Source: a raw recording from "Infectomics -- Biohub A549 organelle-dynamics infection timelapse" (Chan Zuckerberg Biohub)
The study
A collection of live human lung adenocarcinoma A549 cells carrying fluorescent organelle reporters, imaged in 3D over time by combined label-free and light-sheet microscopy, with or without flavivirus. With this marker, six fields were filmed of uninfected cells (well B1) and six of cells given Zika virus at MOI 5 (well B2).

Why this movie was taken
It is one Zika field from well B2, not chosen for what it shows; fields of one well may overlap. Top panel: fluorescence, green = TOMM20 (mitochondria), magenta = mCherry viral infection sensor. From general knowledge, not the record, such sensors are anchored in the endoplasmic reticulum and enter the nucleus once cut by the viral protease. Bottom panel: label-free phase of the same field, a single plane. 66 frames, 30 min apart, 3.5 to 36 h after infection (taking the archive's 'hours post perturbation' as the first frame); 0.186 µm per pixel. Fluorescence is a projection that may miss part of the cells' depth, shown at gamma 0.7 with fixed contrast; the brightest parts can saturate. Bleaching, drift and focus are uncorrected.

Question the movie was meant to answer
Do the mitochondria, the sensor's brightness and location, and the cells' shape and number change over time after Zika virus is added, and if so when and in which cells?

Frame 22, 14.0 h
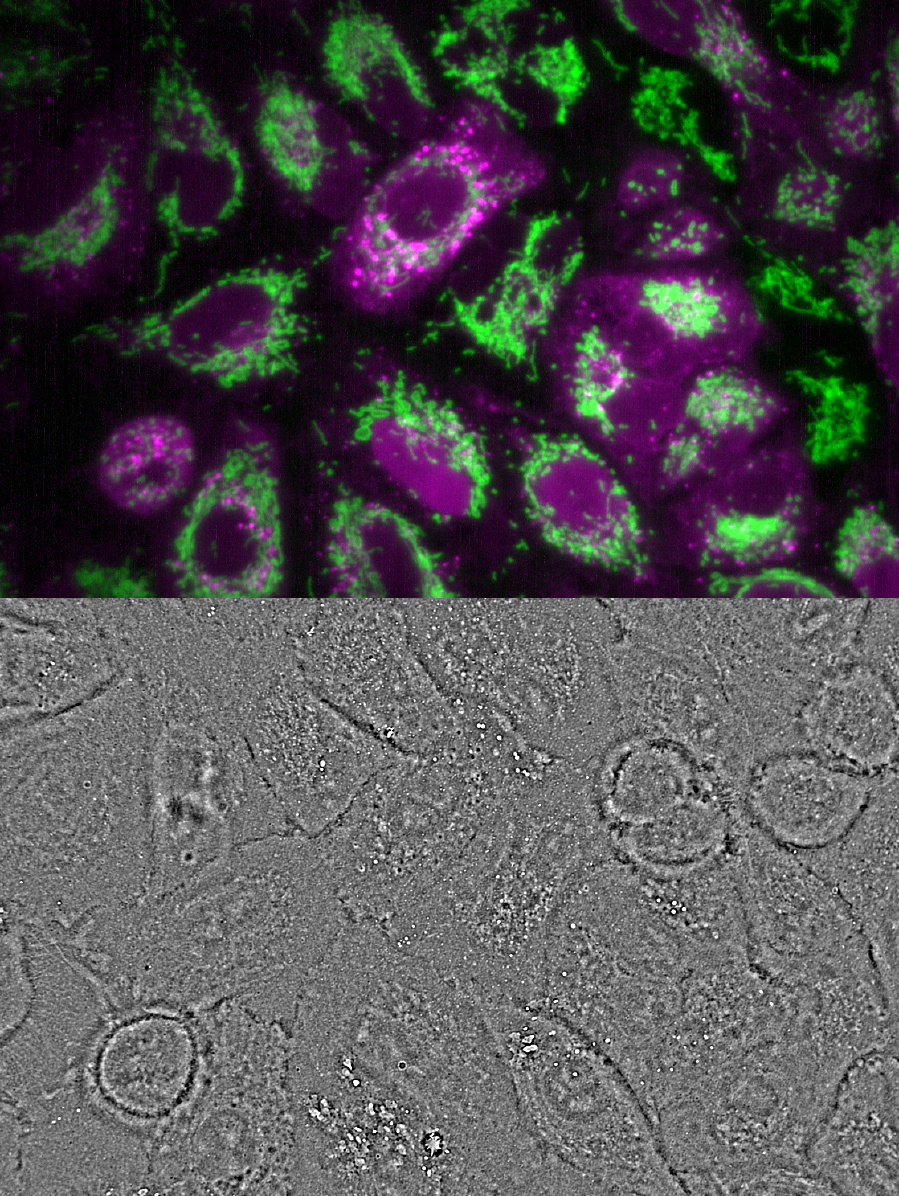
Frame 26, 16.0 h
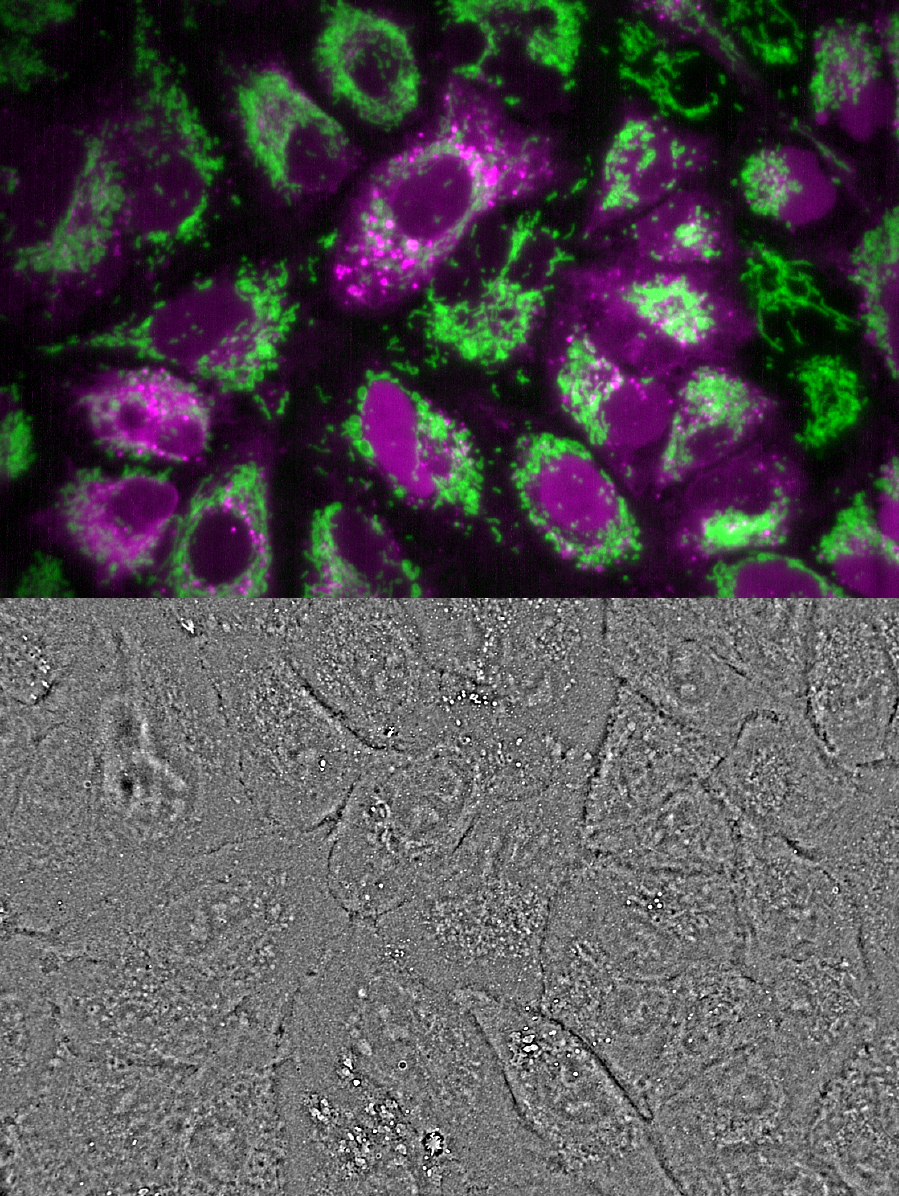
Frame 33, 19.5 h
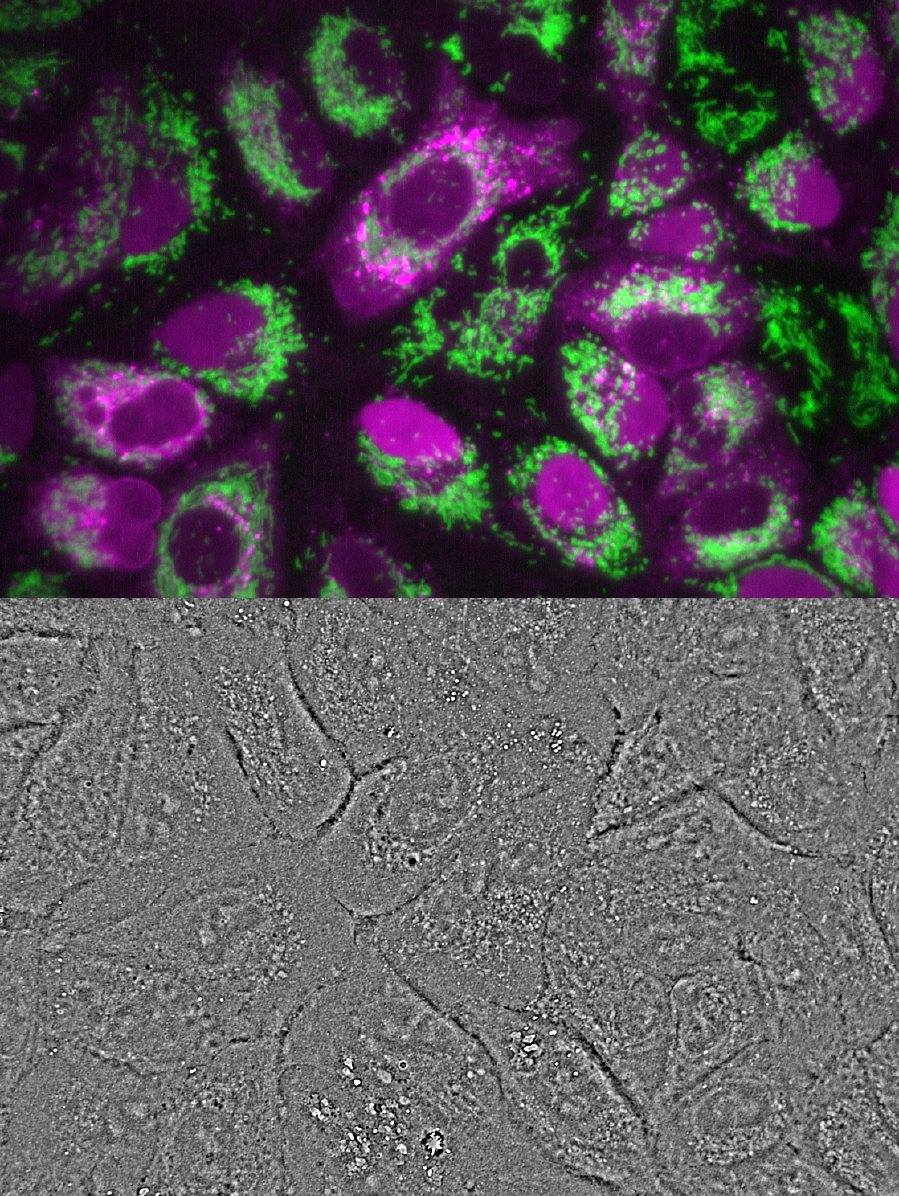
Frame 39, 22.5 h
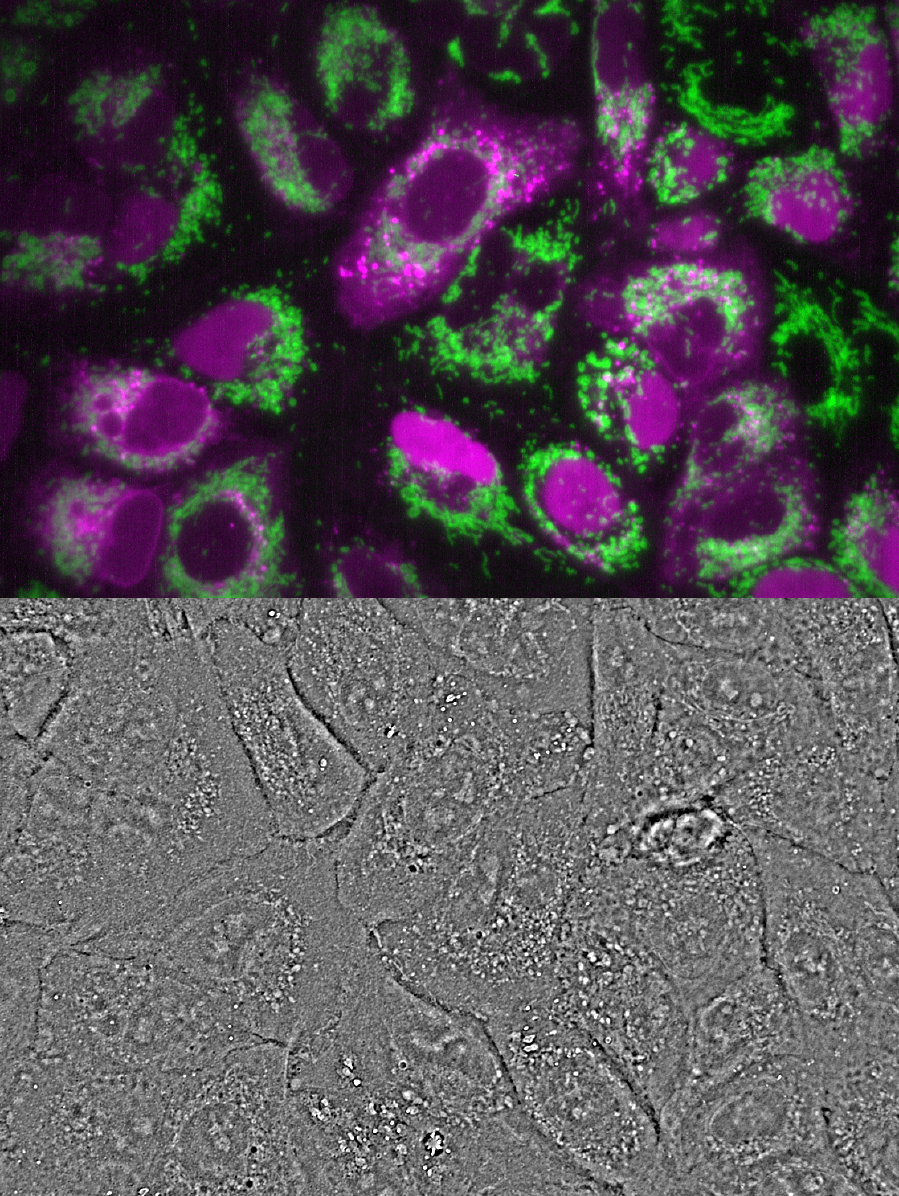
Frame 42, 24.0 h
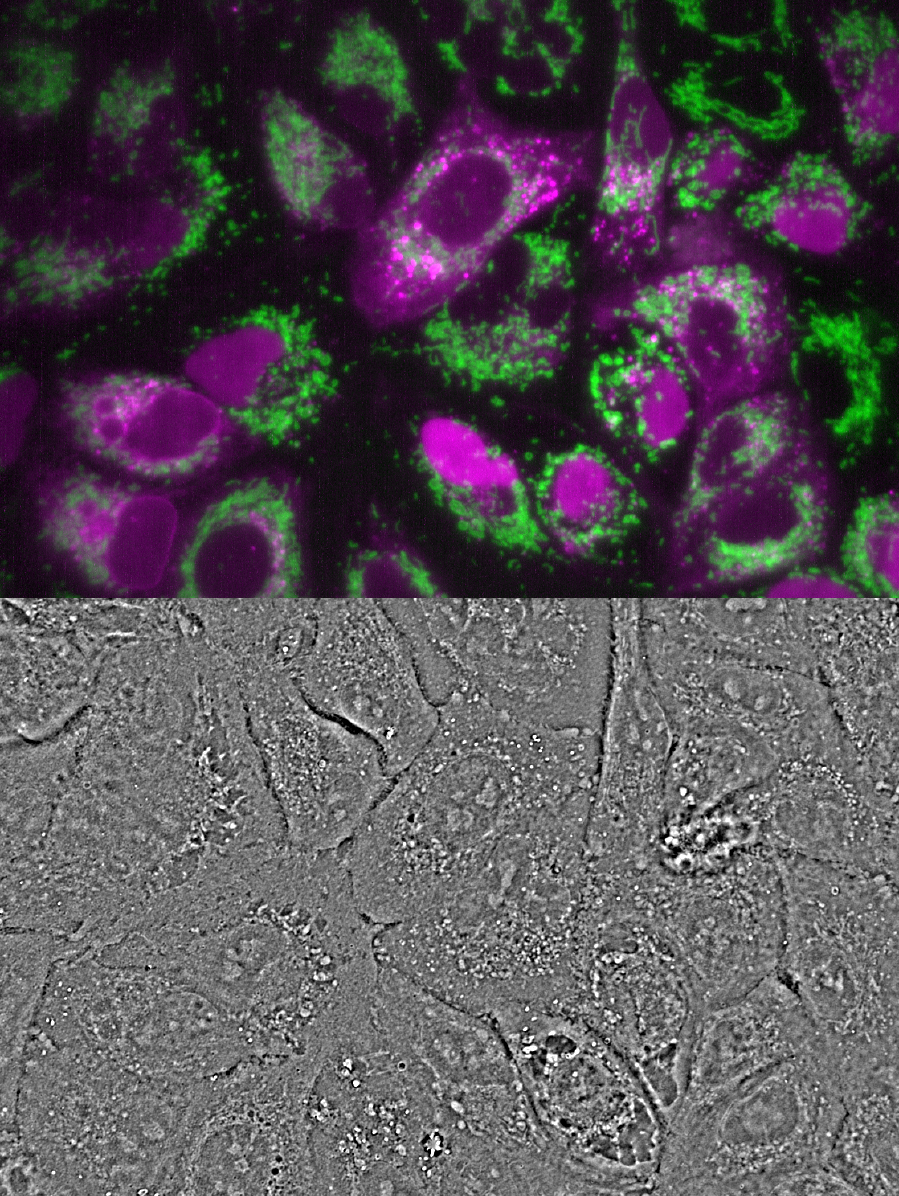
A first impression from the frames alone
Daughters of two simultaneous divisions share sensor conversion and later type of decline. Seen: both mothers round by 13.5 h and divide by 14.0 h. All four daughters gain nuclear sensor within about one to four hours. One pair collapses (about 23 and 27.5 h); the other vacuolates or opens clear spaces and stays attached. Inference: the fate type may be set in the mother, by shared viral load or inherited host state. The synchronous divisions suggest, but do not show, that the two mothers were themselves sisters. Only two pairs, so chance is not excluded.

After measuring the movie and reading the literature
Sister cells share sensor signal, not reliably death
Two pairs of newly divided, Zika-exposed lung cells did end alike within each pair, but in other fields 4 of 16 further sister pairs split, one cell dying while its sister survived, so although sisters carry similar infection-sensor signals, their deaths are not shown to be set in the mother.

The tests this claim needs are whether sisters end alike more often than random pairs, whether they do so beyond unrelated neighbours at the same distance, and whether uninfected sisters behave otherwise. The first came out against it; the other two were not run, because too few pairs could be matched and control lineages were not followed.

The starting events are real. Two cells round up by 13.5 h and have split by 14.0 h; one pair of daughters collapses at 22.5 and 27.5 h, the other vacuolates or opens clear spaces and is attached at 36 h. The sensor claim is narrower than stated: the surviving pair clearly gains nuclear sensor after division, whereas the dying pair shows no clear rise over its mother. Unrelated neighbours gain sensor in the same hours, and an unrelated cluster cell dies at 27 h.

Following 18 sister pairs in five fields of one well gives one pair that dies together, four that split and 13 with no death seen. Random pairing of six deaths among 36 cells expects 5.1 split pairs, so four is unremarkable (P = 0.39). Among eight pairs judged both converted, three split against 3.7 expected. In one split pair the sisters convert within an hour of division, then one collapses at 28 h and the other is intact at 36 h. In another, only one sister converts and dies. Three cells showed clear spaces or vacuolation before collapse, so the two 'types' may be stages of one course cut off by the end of filming; that is inferred.

Sisters do resemble each other in how the sensor is distributed: the nucleus/surround ratio differs by 0.34 log units within pairs against 0.60 for random pairs in the field (p = 0.001), and still 0.29 against 0.51 without the two original pairs and a sensor-dark pair. The nuclear level alone is weaker (p = 0.06 to 0.13). Inherited expression, shared surroundings and inherited virus would each do this and were not separated.

Nothing suggests the mothers were sisters: one sat in the cluster while the other came in from the right edge. Projection could confuse overlapping nuclei in the small dying pair, but not the collapses seen in phase.

The nearest paper opened reports that A549 sisters tend to die by the same type under a toxin (PMC6039982); cisplatin gives a death-time correlation of 0.64 (PMC6299096). With six deaths I could not detect an effect of moderate size, and an excluded pair in 001000 may have died together. Fate set in the mother is therefore unsupported rather than refuted.

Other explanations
1. Fate type set in the mother. For: A and B each match, and their mothers differ before division (289-428 against 151-222); precedent under toxin and drug. Against: 4 of 18 pairs split, about what chance gives. A partial effect remains possible; about 20%.
2. Neighbourhood. For: sisters are adjacent, and unrelated C collapses at 27 h near A1 (27.5 h). Against: split sisters are adjacent too. The within-field null does not match distance, so proximity could explain the sensor similarity; a distance-matched test was not run.
3. Inherited sensor expression rather than virus. For: a pair with no sensor in either daughter. Against as sole cause: the ratio, less tied to expression level, is also shared. Not separated without a control.
4. The mothers were sisters. Any such division precedes filming. Against: at 3.5-5.5 h B enters from the right edge about 50 µm from A (by eye), with different mitochondria and sensor. About 5%.
5. Imaging artefact. The divisions and most collapses are seen in phase. A single projection could misread overlapping nuclei, chiefly in A1/A2, and background steps affect absolute levels; both sisters are measured at the same frame, so a field-wide step cannot make a pair split.

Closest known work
PMC6039982 (opened, find-passages), nearest: A549 cells tracked under yessotoxin; states that sister cells tend to die by a similar type of death, estimates the correlation, and shows sisters sharing vacuoles. Same: A549, live lineages, two visible death classes. Differs: toxin, many pedigrees, positive result.
PMC6299096 (opened, find-passages): colon cancer cells under cisplatin; death-time correlation about 0.64 in 93 sister pairs, not explained by proximity. Same test; differs in stimulus and power.
PMC9640912 (not opened): protease-dependent live reporter in single dengue-infected cells; sisters not mentioned in the opening shown.
PMC9555206 (not opened): Zika-induced vacuoles as a signature of paraptosis in neural progenitors; bears on vacuolation, not lineage.
PMC6303304 (not opened): sister correlations in division and apoptosis under chemotherapy.
Left as new: sister comparison of a protease-type sensor and of death after a flavivirus; not found in open-access titles and abstracts searched.

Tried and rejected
Field overlap: phase correlation is dominated by a fixed pattern, green gives only small corner matches; overlap neither shown nor excluded.
Automated counts of bright nuclei and refractile bodies did not separate Zika from control and missed known collapses; discarded.
First sensor test (wider search) gave 0.33 against 0.68 (p = 0.01) for level but had taken a neighbour's signal in 000001 (226 in place of 166, which hid a conversion split); replaced by a check. In the 15 pairs other than A, B and the dark pair, level alone is not significant (p = 0.10-0.13).
In 000000 one daughter read low at frame 36 (182, ratio 0.9) before reaching 306-527 later, so 'both converted' there depends on when it is judged. Without that pair: 2 split of 7, P(2 or fewer) = 0.44.
A possible 001000 pair, both lost at about frames 50-52, was excluded because its division was not seen; if real it would be a second pair that died together, and would favour the first reader.
Picture sheets in checks were not displayed (limit reached), so several surviving pairs rest on coarse montages, and 'no death seen' is to the last sampled frame in view. Grading was by one reader, unblinded.

